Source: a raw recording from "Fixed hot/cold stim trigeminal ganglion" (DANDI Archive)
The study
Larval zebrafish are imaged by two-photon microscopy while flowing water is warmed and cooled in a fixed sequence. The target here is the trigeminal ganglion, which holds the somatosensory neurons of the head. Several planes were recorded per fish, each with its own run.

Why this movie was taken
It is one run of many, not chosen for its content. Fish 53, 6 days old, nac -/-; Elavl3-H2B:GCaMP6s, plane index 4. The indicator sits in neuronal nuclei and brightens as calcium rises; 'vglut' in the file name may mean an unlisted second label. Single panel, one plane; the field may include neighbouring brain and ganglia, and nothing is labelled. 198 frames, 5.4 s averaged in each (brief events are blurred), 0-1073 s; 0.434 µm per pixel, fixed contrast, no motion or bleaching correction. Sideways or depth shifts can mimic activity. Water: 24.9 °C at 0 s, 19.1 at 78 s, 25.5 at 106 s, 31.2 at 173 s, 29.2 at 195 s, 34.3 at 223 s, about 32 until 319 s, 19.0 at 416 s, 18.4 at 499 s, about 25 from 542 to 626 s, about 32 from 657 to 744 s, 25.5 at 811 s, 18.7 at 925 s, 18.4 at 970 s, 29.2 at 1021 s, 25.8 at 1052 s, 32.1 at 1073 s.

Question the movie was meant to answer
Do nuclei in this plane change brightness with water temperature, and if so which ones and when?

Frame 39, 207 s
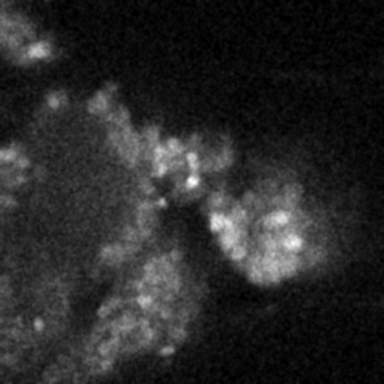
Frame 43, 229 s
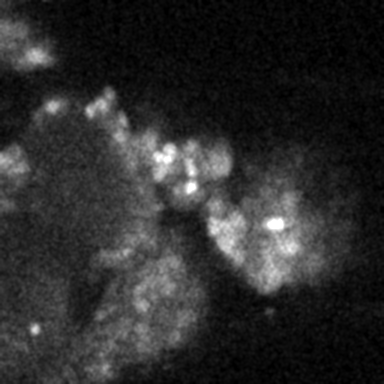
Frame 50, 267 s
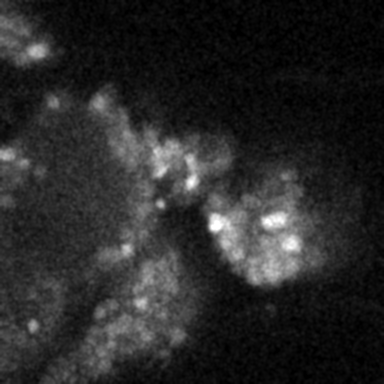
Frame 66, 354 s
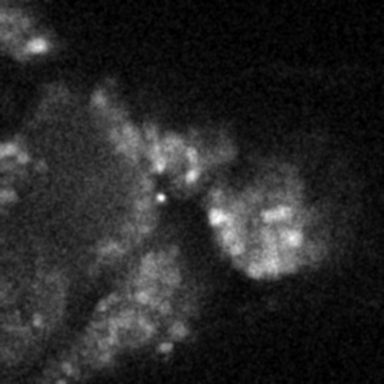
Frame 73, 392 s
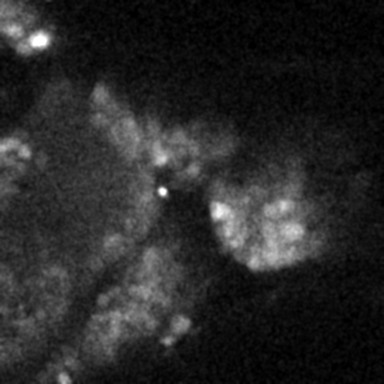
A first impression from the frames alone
Thermal hysteresis: a patch cell turns on late in heating and stays on well below the temperature that switched it on. Seen: this nucleus becomes bright only after water has reached about 31-32 °C (by 191 s and again from 686 s). It stays bright on plateaus and is still distinct near 27 °C in both coolings (354 s and 795 s), then is lost as water cools further. At similar depth it was about a third as bright near 25 °C before heating. Inference: the rise and fall do not follow one temperature curve, so the cell may integrate heat, receive persistent drive, or have sensitised channels. Slow tissue cooling behind the water probe, or slow nuclear indicator decay, could produce part of the lag, though seconds-scale decay is short compared with the delay.

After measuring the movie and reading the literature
A warm-responding cell lags water temperature by half a minute
One cell nucleus beside the trigeminal ganglion of a larval zebrafish brightens late in heating and stays bright well into cooling, in both full heating cycles, as if it followed a running average of temperature over roughly 25-40 seconds; why it does so is unknown.

A nucleus on the deep side of the small patch between presumed brain and ganglion behaves as the first reader said, in 2 of 2 full cycles. It begins to rise near 30-31 °C, keeps rising while the water is flat or cooling, and is still bright at 27 °C in both coolings. It crosses half-maximum at 30.8 and 32.5 °C going up, 24.9 and 26.7 °C going down.

Three decisive tests could not be run: temperature at the head, indicator decay in this cell, and imaging at a locked plane. The trap that could be tested is focus, because heating and cooling are seen at different depths. Frames matched in depth and temperature still differ six-fold at 27-29.5 °C (0.063 v 0.381) and three-fold at 29.5-32.5 °C, though few heating frames are available and matching is too sparse below 27 °C.

A single threshold near 27-28 °C on temperature averaged over 25-40 s explains about 96 % of the variance, against 79 % unlagged, and each cycle predicts the other. Separate thresholds are unnecessary, and the second switch-on was not cooler, so lasting sensitisation is not supported. 'Hysteresis' is a fair description, not a mechanism.

Slow heat delivery plus slow indicator is the main rival. Three control nuclei in the same film fit best at 0.5-3 s, against 40 s for 2 of 2 patch nuclei, and tissue motion lags the probe 2-3 s. Yet the warm control adapts and one cold control leads temperature and fits almost any lag. Only one cold nucleus is a firm control, with almost no loop. A plain delay fits as well as averaging.

In fish 50, 2 of 2 patch nuclei keep a loop after depth matching, with shorter lags of 16 and 9 s. Without depth correction, 8 of 17 well-fitted warm nuclei in four movies are slow (16 s or more), 7 of them in this one fish; fish 79 has 0 of 3. A nucleus at the same position in plane 5 switches off early, against the reading unless it left focus. This is therefore not a general property of warm cells here.

Seen: one late-on, late-off nucleus whose loop survives depth matching. Untested: cell type, and whether channels, input or calcium clearance are slow. Delayed, sustained warm responses are known in mammals, so the kind is ordinary; the half-minute lag near the zebrafish trigeminal ganglion was not found in print.

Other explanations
1. Focus: for, heating and cooling planes differ, matching uses few heating frames. Against, loop survives matching three- to six-fold in 2 of 3 temperature bands, third too sparse. About 0.08 as main cause; it shifts tau (25 to 40 s when corrected).
2. Slow heat delivery plus nuclear-indicator decay: for, probe is not in the head, and two of three controls may adapt or lead, hiding a common lag; a common delay of 12 s would reconcile first rise near 30.5 and first fall near 26.5 °C (inference). Against, cold nucleus (36,14) shows no loop, tissue motion lags 2-3 s. About 0.20.
3. True memory with separate on and off thresholds, or heat-sensitised channels: for, residue at 25 °C after heat (depths differ). Against, the second switch-on was not cooler (32.5 v 30.8 °C) and one lagged threshold suffices. About 0.07.

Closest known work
Nearest opened: PMC9946826 (passages), mouse cortex: warm cells give delayed, sustained responses, as slow warm C-fibres do in the periphery. Same: late, sustained warm response. Differs: mammal, cortex, seconds-long stimuli; no heating/cooling loop in the passages read. Left as new: a depth-matched loop and a lag of tens of seconds in one zebrafish nucleus near the trigeminal ganglion.
PMC12151342 (passages): larval zebrafish, same indicator line, temperature and behaviour; no such lag in the passages read.
PMC6719031 (abstract opening only): repeated heating lowers TRPV3 threshold; predicts an earlier second switch-on, not seen here.
PMC6235889 (abstract opening only): sensitised TRPV3 structures.
PMC10849389 was opened by a mistaken id and is unrelated; the intended zebrafish thermal navigation paper was not read.

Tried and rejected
Patch registration failed at 1013-1024 s; frames excluded. Delay and averaging cannot be told apart by fit. Ganglion nucleus (245,272) was too noisy for lag; a ganglion-edge nucleus that also brightens in cooling was not separated from depth. Other-movie taus have no depth correction. No printed H2B-GCaMP6s decay value found; internal cells were used instead, imperfectly. A check was refused (search limit).
Could the processing have made it? Averaging 13 frames (5.4 s) and a 3-frame median in checks blur timing by seconds, symmetrically, not by 25 s; gamma was inverted; the 1.2 px smoothing does not act in time. The single optical plane could make a loop, and was tested by depth matching. Searching for the brightest nearby spot biases weak signals upward, which would shrink the difference.

